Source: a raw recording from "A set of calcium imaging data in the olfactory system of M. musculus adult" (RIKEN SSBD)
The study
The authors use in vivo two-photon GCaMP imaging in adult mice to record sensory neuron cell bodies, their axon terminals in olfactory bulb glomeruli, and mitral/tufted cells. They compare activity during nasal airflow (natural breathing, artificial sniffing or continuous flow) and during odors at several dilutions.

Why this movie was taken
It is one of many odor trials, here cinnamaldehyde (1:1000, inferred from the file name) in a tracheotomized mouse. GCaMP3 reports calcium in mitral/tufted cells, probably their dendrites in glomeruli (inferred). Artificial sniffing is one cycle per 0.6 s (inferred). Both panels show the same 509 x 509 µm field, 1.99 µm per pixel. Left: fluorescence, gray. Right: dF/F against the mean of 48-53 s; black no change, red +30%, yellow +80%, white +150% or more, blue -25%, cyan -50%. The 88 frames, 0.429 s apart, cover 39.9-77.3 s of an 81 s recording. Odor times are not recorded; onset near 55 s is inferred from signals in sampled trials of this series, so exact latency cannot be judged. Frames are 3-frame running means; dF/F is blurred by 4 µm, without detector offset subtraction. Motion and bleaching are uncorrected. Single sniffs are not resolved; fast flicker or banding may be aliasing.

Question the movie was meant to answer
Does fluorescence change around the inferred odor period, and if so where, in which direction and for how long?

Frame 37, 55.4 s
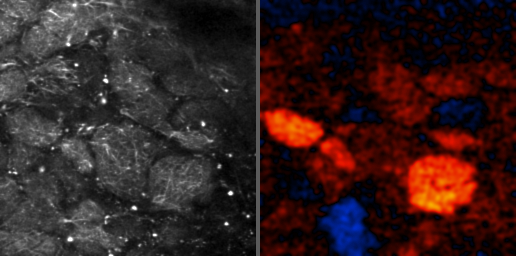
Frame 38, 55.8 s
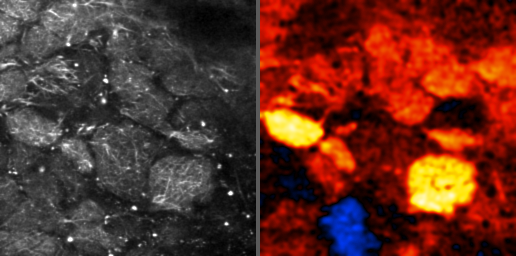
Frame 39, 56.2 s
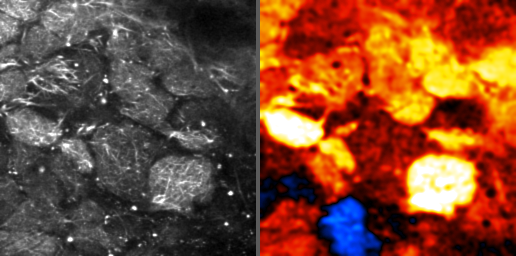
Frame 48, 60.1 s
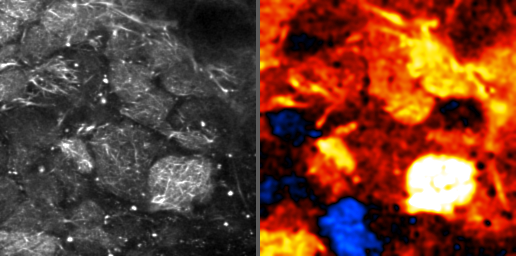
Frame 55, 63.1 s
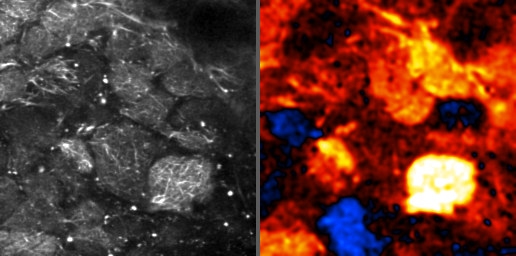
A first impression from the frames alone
One glomerulus fires, falls silent during the odor period, then switches back on for at least 8 s. Seen: the whole oval is among the first to respond at 55.4 s, peaks at about 56.2-56.7 s, is at reference by about 59.2 s and slightly below until 68.7 s. It then refills within its own borders and stays near 60-70% from 73.4 s almost to the end. Notes report the same sequence in two repeats. Known: strong stimulation can drive receptor neurons into adaptation or depolarization block, and nasal mucus enzymes can convert aldehydes. Inference: it could be a high-affinity glomerulus that saturates and recovers as concentration falls. The late plateau is long for simple release from inhibition. A response to a converted or retained product, or persistent network activity, is also possible.

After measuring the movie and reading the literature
Glomerulus fires, goes silent mid-odor, then returns
In three repeats in one mouse brain, a single cluster of smell-processing nerve endings fired when a cinnamon odor seemed to arrive, fell silent while most neighbors stayed active, then switched back on for at least 8 seconds as they stopped.

Glomeruli collect the input of one receptor type and pass it to mitral and tufted cells. The cause of what follows is untested: there is no dilution series, terminal imaging, odor trace, blank or second odor duration, and the one indirect test I could run does not support the preferred cause.

Seen. In this cinnamaldehyde trial most responding glomeruli rise near 55 s, sag, and fall from about 67.4 s. One oval glomerulus rises with the first responders, peaks at 56.2-56.7 s, returns to baseline by 59.2-59.7 s and stays slightly below it until about 68.5 s while the round glomerulus stays strongly active. It rises again from 68.7-69.1 s and holds a plateau to the end of the file. The sequence is in 3 of 3 trials and in 1 of 18 regions tested. These are repeats in one field: one glomerulus, odor and dilution.

The outline and internal pattern match between phases, also after removing resting brightness. Drift is below half a pixel, saturation negligible, and the surrounding ring does not follow. Three-frame averaging blurs times by about 0.4 s but cannot make the silence or the return. The reference window and offset affect the size of the small dip. The excerpt ends before the return does.

Inferred. The fall has a time constant of 1-1.35 s, as fast as the round glomerulus after 67.4 s, so activity probably nearly stops. A sensitive input driven beyond its range, recovering on residual odor, would fit. Sensitive M/T glomeruli lose response at high concentration, explained there by interglomerular inhibition, and glutamate input adapts more at high concentration. Receptor and bulb causes cannot be separated.

Against it: early onset does not predict late activity; other glomeruli start as early and do neither; onset order among early responders is below frame resolution; and residual odor should wane, while the plateau does not in about 4 s.

Simple release from inhibition is less likely: a suppressed glomerulus nearly recovers before the oval rises and only reaches baseline, and others dip below baseline late. A converted product could explain the plateau but not the silence alone.

Literature. The nearest paper opened, PMC11908152, shows rise-then-fall across concentrations. OFF responses and biphasic input are also in print. Left as new is the within-stimulus silence and sustained return of a whole M/T glomerulus. Two possibly closer papers could not be opened, and the source figure, which may plot these trials, was unavailable.

Decisive test: a dilution series with terminal imaging, an odor trace, two durations and blank air.

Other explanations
1. Bulb inhibition during odor, then release or rebound: about 23%.
For: mid-odor dip below baseline; another glomerulus suppressed throughout (-0.28); OFF responses are known.
Against: the suppressed glomerulus is nearly recovered by 67.8 s (-0.09), about 1 s before the oval rises, and only returns to baseline; centre (-0.14) and bottom-left (-0.26) are below baseline while the oval is active; several flat seconds is long for rebound.
2. A metabolite or retained product drives a separate late phase: about 14%.
For: slow rise, long plateau; a small glomerulus with no early response rises from about 62 s to +0.34.
Against: the rise follows the neighbors' fall (one duration only, so a fixed delay from onset is not excluded); does not by itself explain the silence. Untested.
3. Cinnamaldehyde as slow or partial antagonist, or an early-arriving impurity: about 9%. Untested.
4. Persistent network or M/T discharge: about 6%. Does not explain the silence.
5. Motion, refocus, bleaching, saturation, averaging or display: under 2%, excluded by drift, ring, landmarks and repeats.
6. Sniff or flow change at odor end: about 1% alone; a field-wide cause should not respect one border.

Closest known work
Nearest opened: PMC11908152 (passages). Same: M/T glomeruli, responses that rise then fall with concentration, larger drop in sensitive glomeruli, modelled by interglomerular inhibition. Differs: across concentrations, stated not to be rapid adaptation within a stimulus, still excited. What is left as new: silence within one stimulus and a sustained return afterwards, in one whole glomerulus.
- PMC8059884 (passages). Same: adapting and biphasic glutamate input to M/T dendrites (biphasic 3.5% of pairs), more adaptation at higher concentration, some input outlasting odor. Differs: 2-4 s odor; no fire-silence-return in passages read.
- PMC4219419 (passages). Same: occasional mitral-cell OFF responses, none in almost 1000 tufted cell-odor pairs. Differs: single cells.
- PMC3578271 (passages). Same: OFF responses verified by varying odor duration. Differs: juxtaglomerular cells, transient.
- PMC3610170 (passages). Warns that sniff bursts in awake mice can mimic offset responses.
- PMC4585128 (abstract; opened, no matching passage). Habituation of later responses by reduced receptor input.
- PMC6666444 and PMC3761593: attempted, not in the open collection; titles suggest they may be closer than any of these.

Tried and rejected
- Onset latency as predictor of after-response: null on tiles (rho 0.04, p 0.33), null and opposite in sign on regions (rho -0.30, p 0.37). Excluding the oval, tiles give 0.13, weak and spatially dependent. Counts against the sensitivity reading.
- Other glomeruli with the same sequence: 0 of 17.
- Early-late map similarity as a resting-brightness effect: tested, survives (partial r 0.76-0.81), but is not proof of the same cells.
- Plateau decay: none consistent; one trial rises.
- Motion, duplicates, saturation, spill-over: rejected.
- Gray-panel amplitudes as absolute dF/F: rejected as inflated.
- A guessed paper id was an unrelated paper, unused.

